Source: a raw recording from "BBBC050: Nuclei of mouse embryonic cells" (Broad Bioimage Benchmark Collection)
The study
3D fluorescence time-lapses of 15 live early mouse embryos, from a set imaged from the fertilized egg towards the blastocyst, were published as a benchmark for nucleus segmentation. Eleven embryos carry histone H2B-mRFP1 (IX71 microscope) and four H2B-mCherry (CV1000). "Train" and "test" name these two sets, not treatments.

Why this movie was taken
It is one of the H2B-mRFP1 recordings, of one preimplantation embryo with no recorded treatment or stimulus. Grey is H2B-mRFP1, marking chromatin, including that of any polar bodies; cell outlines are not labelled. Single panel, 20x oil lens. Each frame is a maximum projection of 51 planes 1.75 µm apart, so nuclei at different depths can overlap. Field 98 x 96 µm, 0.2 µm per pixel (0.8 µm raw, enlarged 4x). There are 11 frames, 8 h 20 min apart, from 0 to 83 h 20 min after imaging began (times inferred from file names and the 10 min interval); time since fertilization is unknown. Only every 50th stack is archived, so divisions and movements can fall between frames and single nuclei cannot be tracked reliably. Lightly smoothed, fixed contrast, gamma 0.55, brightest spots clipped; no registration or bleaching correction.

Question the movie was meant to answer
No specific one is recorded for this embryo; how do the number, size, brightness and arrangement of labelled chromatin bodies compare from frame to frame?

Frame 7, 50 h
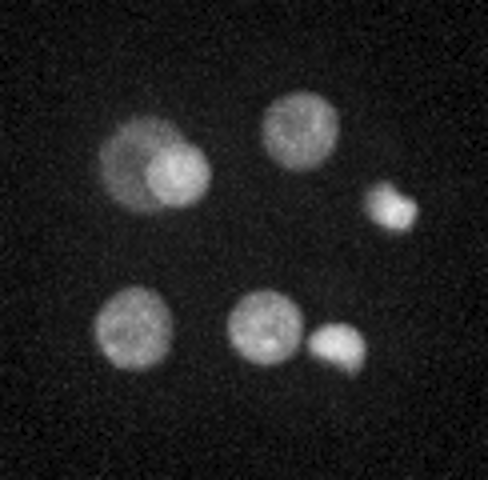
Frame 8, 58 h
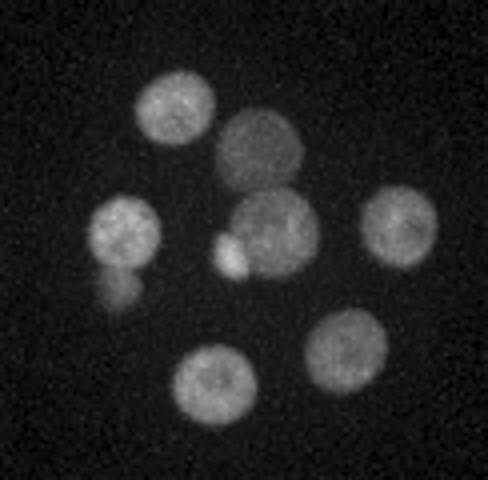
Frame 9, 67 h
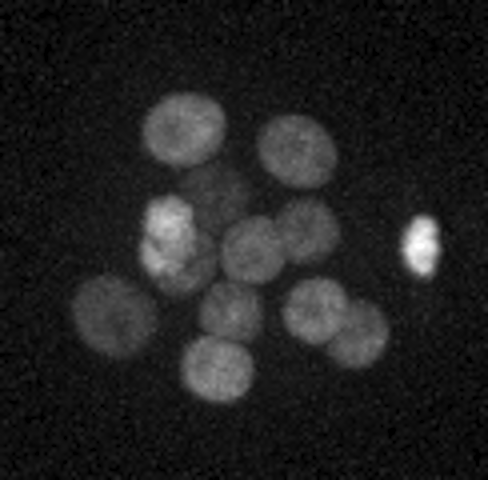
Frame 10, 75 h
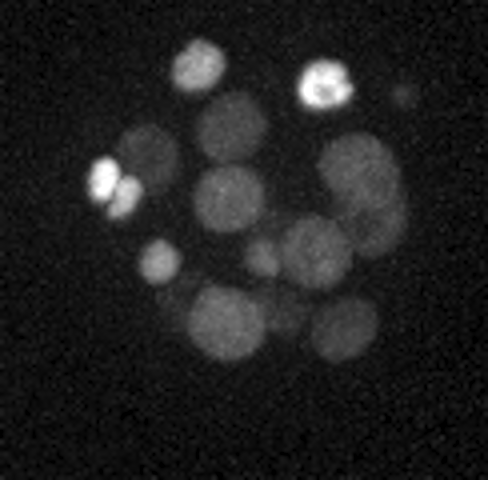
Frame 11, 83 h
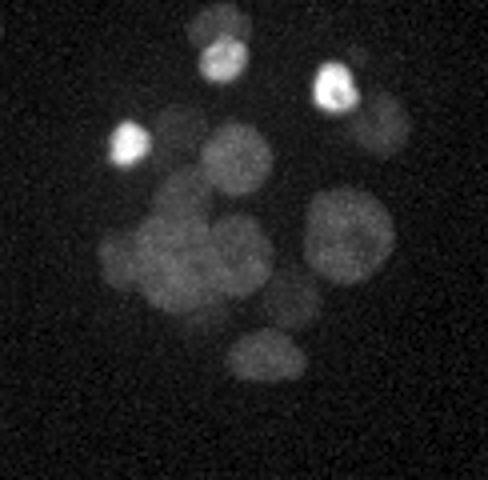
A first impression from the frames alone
Three condensed chromatin bodies keep nearly the same arrangement for about 8 h. Frames: three bright bodies form almost the same triangle at 75 and 83 h (25, 29 and 46 µm becoming 23, 26 and 43 µm). Two of them keep their H2B signal to within about 10%, and the ring-like one keeps a dark spot. Established: a normal mitosis is far shorter than 8 h. Inference: these are probably the same cells, either arrested in mitosis or dying with condensed chromatin. If they are arrested, several blastomeres failed mitosis at about the same time. New divisions in neighbouring cells remain possible.

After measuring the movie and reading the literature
Three compact nuclei keep a pattern, identity unproven
In one mouse embryo that fell behind its sisters, three of four bright compact nuclei lie in nearly the same pattern in two pictures taken 8 hours apart; they may well be the same stopped or dying cells, but the pictures cannot prove that they are the same cells, dying, or stuck in division.

What cannot be settled comes first. Whether these are the same cells, and whether they are dying or arrested, needs the missing 10 min stacks or markers. Two substitute tests did not help: texture did not identify the bodies, since a cross-pair correlates at 0.84 against 0.76 for the ring-like body with itself, and interphase nuclei do not follow the same movement.

The embryo lags. It was still in its first mitosis at 8 h; at 83 h it has about 14 visible nuclei and no cavity, while sister Emb04 has a cavity at 75 h and Emb01 is blastocyst-like at 83 h. At its upper edge, three of the four bright compact bodies seen at 75 h have a candidate partner at 83 h.

The first reader's geometry is right: 25.2, 29.6 and 46.4 µm become 22.7, 25.4 and 42.4 µm, with a 2.2 µm residual after a 10 degree rotation. Four nuclei of Emb04 that probably persist over the same interval length fit with 4.6 µm, so this is as tight as retained cells give. Signal is kept within about 11% in two bodies but falls 24% in the third, with clipping in the two brightest.

Against it, the left body changes from paired rods to one mass, the middle one is merely compact, and the fourth was lost. Brightness-fixed labels make the match 0.2-0.3% by chance; any three of four, 4-5% for random points and 7% for this embryo's own interphase nuclei. Projection hides depth, and sparse sampling could make different dividing cells look persistent.

A bright condensed pair in Emb01 at 42 h is gone at the next frame, as expected of division. Bodies above five times the median occur in 2 of 2 embryos without a cavity and 0 of 2 that progressed; the cut-off was chosen afterwards, so this is only a hint.

I lean to the same stopped, dying cells (45%), over different dividing cells (33%) and mitotic arrest (17%). Mouse blastocyst-stage mitosis takes about 50 min; spindle poison at the 2-cell stage prolongs it, to 293 +/- 146 if the printed values are minutes, so 500 min is long but not impossible.

The source paper, in the parts read, reports no such cells. Condensed dead cells and morula arrest after segregation errors are known in mouse. This is a modest example of a known kind at best.

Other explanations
(1) Different dividing or newly divided cells at each time, about 33%. For: no intermediate stacks; chance match up to 7%; A looks like a telophase pair at 75 h; texture matches A to C better than C to C; the bright bodies at 67 h lie elsewhere, by eye; in Emb01 a bright condensed pair at 42 h is gone by 50 h. Against: brightness-ordered match is 0.2-0.3% by chance.
(2) The same cells in prolonged mitotic arrest, about 17%. For: C could be a prometaphase ring seen end-on; A's rods resemble separating plates; C's crude content proxy (256, then 213) exceeds several but not all interphase nuclei (46-280). Against: B is not mitotic-looking; A's pair becomes one body; mouse blastocyst-stage mitosis is about 50 min. Nocodazole-treated 2-cell embryos are reported at 293 +/- 146 (control 63 +/- 24), printed as '%'; if minutes, 500 min is 1.4 SD above that mean, long but not impossible. Arrest followed by death cannot be separated.
(3) Polar bodies, about 3%: a separate faint body (about 0.05 of scale) at 75 h fits one.
(4) Imaging artefact, about 2%. The frames are not duplicates, and clipping or gamma changes sums, not the bodies' existence. Maximum projection hides depth, so the true 3D triangle is unknown and could differ; A's single body at 83 h could be two overlapping ones; interval sampling could itself make different cells look persistent. The last is counted in rival 1.

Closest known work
NEAREST: PMC6972754 (opened by search terms). H2B-mCherry live imaging of ICR mouse embryos; 30 of 231 stopped as morulae and 25 of those 30 had severe (grade 4) segregation errors. Same: live H2B imaging, failure to reach blastocyst. Differs: the passages read do not follow persistent compact bodies. Left as new: only this one embryo's pattern over one 8 h 20 min interval, with identity unproven.
PMC8085119 (opened by terms): dead cells with condensed chromatin in mouse blastocysts, some extruded; some dead cells persist. Differs: fixed, marker-stained blastocysts.
PMC5575028 (opened by terms): human arrested embryos and cells excluded from blastocysts with chromosome loss. Differs: human, genotyping.
PMC10965688 (opened by terms): normal and nocodazole-prolonged mitosis in mouse zygotes and 2-cell embryos. PMC7618924 (opened by terms): mouse blastocyst-stage mitosis about 50 min. PMC3123354 (opened by terms): checkpoint overexpression or nocodazole arrests one-cell mouse embryos. These concern timing or perturbed arrest, not untreated multi-cell arrest at this stage.

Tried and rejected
Polar-body landmark: the automatic search in frame 11 landed on the flank of C, so it is not used. Registration by interphase nuclei came out against a shared movement. Texture correlation came out unspecific: a cross-pair beat C-C. Automatic peaks over-split overlapping nuclei, so nuclei were placed by hand and counts are approximate. The content proxy spans 46-280 in interphase nuclei, too wide to tell mitotic from dead chromatin. Tracing the bodies back to 67 h was done only by eye. One search located the source paper, and the eight other searches found no report of this pattern.

